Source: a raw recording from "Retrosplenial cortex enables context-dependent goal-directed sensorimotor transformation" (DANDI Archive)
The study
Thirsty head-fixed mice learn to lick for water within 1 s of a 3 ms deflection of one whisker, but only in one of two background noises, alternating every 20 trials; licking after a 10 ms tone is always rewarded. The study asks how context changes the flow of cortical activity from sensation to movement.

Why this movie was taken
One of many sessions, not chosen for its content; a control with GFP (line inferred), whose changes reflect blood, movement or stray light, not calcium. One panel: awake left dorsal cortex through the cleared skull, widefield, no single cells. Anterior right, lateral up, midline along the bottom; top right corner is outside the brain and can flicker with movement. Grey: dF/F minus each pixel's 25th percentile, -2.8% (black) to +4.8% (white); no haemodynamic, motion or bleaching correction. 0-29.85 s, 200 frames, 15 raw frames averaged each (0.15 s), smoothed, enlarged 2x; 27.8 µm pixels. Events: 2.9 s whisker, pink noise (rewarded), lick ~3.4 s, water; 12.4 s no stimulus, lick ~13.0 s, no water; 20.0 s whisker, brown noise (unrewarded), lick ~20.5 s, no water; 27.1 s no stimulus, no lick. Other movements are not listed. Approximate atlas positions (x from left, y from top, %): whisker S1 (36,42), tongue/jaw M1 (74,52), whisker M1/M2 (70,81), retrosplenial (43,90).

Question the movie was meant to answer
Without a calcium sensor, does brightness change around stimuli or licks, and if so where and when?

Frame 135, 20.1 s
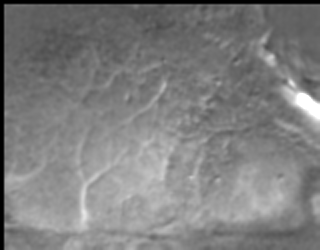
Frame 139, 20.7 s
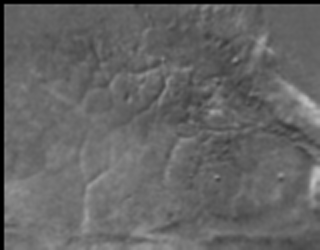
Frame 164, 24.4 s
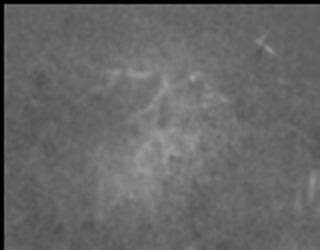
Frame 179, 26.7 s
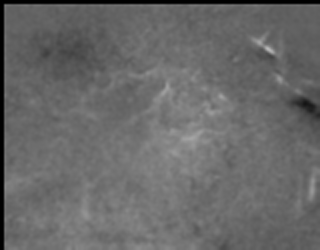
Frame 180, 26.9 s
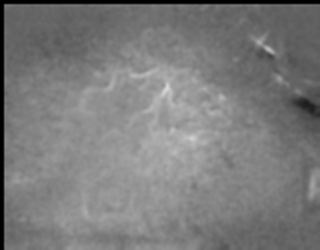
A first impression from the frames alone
The third lick trial has the fast movement signature but almost no arterial dilation, and the tree then turns bright. Seen: at 20.1-20.4 s the medial step resembles the first two trials. At 4.5-5.1 s and 14.8-15.3 s a dark tree follows, but here only a faint patch appears by 22.1 s, and then tissue and branches brighten to 23.9 s. Inference: fast movement and slow hyperaemia are separable, so one cannot be regressed out using the other. Candidates are a shorter lick bout, less arousal, vessels refractory after dilations 5-6 s earlier, or the brown-noise context. The context cannot be isolated from one trial.

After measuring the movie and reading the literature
Third lick: short movement, weak cortical darkening
In one recording of a mouse without an activity sensor, the third of three licking trials darkened the cortex about a third to a half as much as the others; its movement signal was also shorter and it began about 5 s after earlier movement, and these movies cannot tell which mattered.

This mouse carries GFP, not a calcium sensor, so brightness reports blood, displacement and light. Each of three lick trials starts with a fast midline brightening and embossed vessel edges, as if the brain shifted (inference). Seconds later central sensorimotor cortex darkens, with a branching tree after trials 1 and 2; absorption by dilating vessels is inferred, and the link is known for GFP.

The third darkening is weak: 1.51 points against at least 4.40 and 2.95. It is not absent (frames 146-150). Clipping understates trial 1, so display scaling did not create the difference.

The reader's 'same fast signature' holds for peak only. Half-width is 0.30 s against 1.05 and 0.60 s, which stills at the peak hide. The tree 'turning bright' is a return: 1.29 before, 1.40 after.

Can slow flow be predicted from fast movement? Within this movie, yes to a degree. Kernels from the first 19.5 s overpredict when given onset alone (-3.1; observed -1.12) and do better with duration (-1.5 to -1.9) or distortion (-1.1 to -1.55). Among 12-21 pooled bouts, more distortion went with deeper falls at 12 of 12 settings, though within movies only 2 of 5 settings pass p<0.05.

Across lick trials, no. In 9 trials from four GFP movies, half-width, area and distortion do not predict the fall (rho 0.13-0.32), nor in PB201's six (0.03-0.12). This supports the reader's looser claim that the two parts can separate, though not the claim that one cannot help to remove the other. Most awkward for duration, PB201's other session has a 1.80 s step with a fall of 1.59, matching trial 3's 1.51; both began about 5.4 s after earlier movement. Recovery time is therefore a near-equal rival. Its support also varies with bout threshold (rho 0.97, 0.90 or 0.03), and simple recovery from 5.5 s predicts too large a third response.

I lean slightly to short movement (40%) over recovery (35%), because longer movement is known to give larger dilation: 0.8% after 0.5-2 s of whisking, 8.3% after 2-5 s (PMC7758068). Lick counts, video and pupil were unavailable, and context has one trial. The paper averages its GFP controls and concentrates on the first 120 ms. The value is practical: a peak-only movement regressor would mis-size this darkening, and length alone may not suffice.

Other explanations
1. Incomplete recovery after an earlier dilation, about 35%, and able to act with the first. For: in PB201 two lick trials beginning about 5.4 s after a bout fell almost equally (1.51, 1.59) although half-widths were 0.30 and 1.80 s; with bouts defined at 1.0, 5 lick trials ordered by gap nearly perfectly (rho 0.97, p 0.04). Against: rho 0.90, p 0.08 at 1.2 and 0.03 (6 trials) at 0.7; over bouts, p<0.05 in 4 of 12 gap settings including two with other thresholds' rho near zero elsewhere. Exponential recovery from 5.5 s predicts a t3/t2 ratio of 0.71-0.95 against 0.51 observed; it matches only if the small twitch near 16.6 s resets it with a time constant of 8-12 s. By absolute level the two trials differ (minimum -0.27 and -1.14).
2. Spontaneous vasomotion overlapping the trial, about 15%: 8.4% of pooled quiet times fall as far, though this movie's quiet 1st percentile does not.
3. Context, reward or arousal, about 10%: one brown-noise lick trial only. Trial 2 was also unrewarded yet fell 2.95, so reward alone is insufficient. Paper reports slightly smaller pupils in W-.
4. Artefact of averaging, clipping or baseline: 0.15 s frames leave the 0.30 s step only two frames and may lower its peak; clipping hides the depth of trial 1 and flattens peaks; subtracting one percentile per pixel cannot change differences between trials. None makes the weak third response, since clipping shrinks the contrast.

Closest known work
PMC7758068 (opened), nearest. Same: awake head-fixed mice; response to spontaneous movement grows with duration (arteriole dilation 0.8% after 0.5-2 s of whisking, 8.3% after 2-5 s, 10.9% over 5 s; haemoglobin 2.5, 7.1, 12.1 µM). Different: whisking, not licking; vessels and haemoglobin measured directly; longer bouts.
PMC8802326 (opened): review; responses repeat across events of comparable duration and grow with duration, though brief twitches can drive robust changes.
PMC12119086 (opened): GFP without a sensor changes with behaviour and inversely follows vessel dilation; no lick bouts.
PMC9010417 (opened): amount and timing of locomotion alter evoked haemodynamic responses.
PMC6493772 (opened): reward modestly alters task-related responses in monkey V1.
PMC7556878 (one passage opened): locomotion and arterial dilation.
Left as new: only a single lick-trial example in GFP. Nothing closer found on recovery time, by one search.

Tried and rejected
Tree-minus-surround as vessel diameter: fragmented mask, used only for pre/post brightness. A first gap correlation (rho -0.99, n 8) depends on threshold. A kernel trained only on PB201's other session underpredicts all three trials, so size does not transfer. My earlier claim that duration was the clear cause (65%) was lowered after the 9-trial test. Two searches found nothing closer.

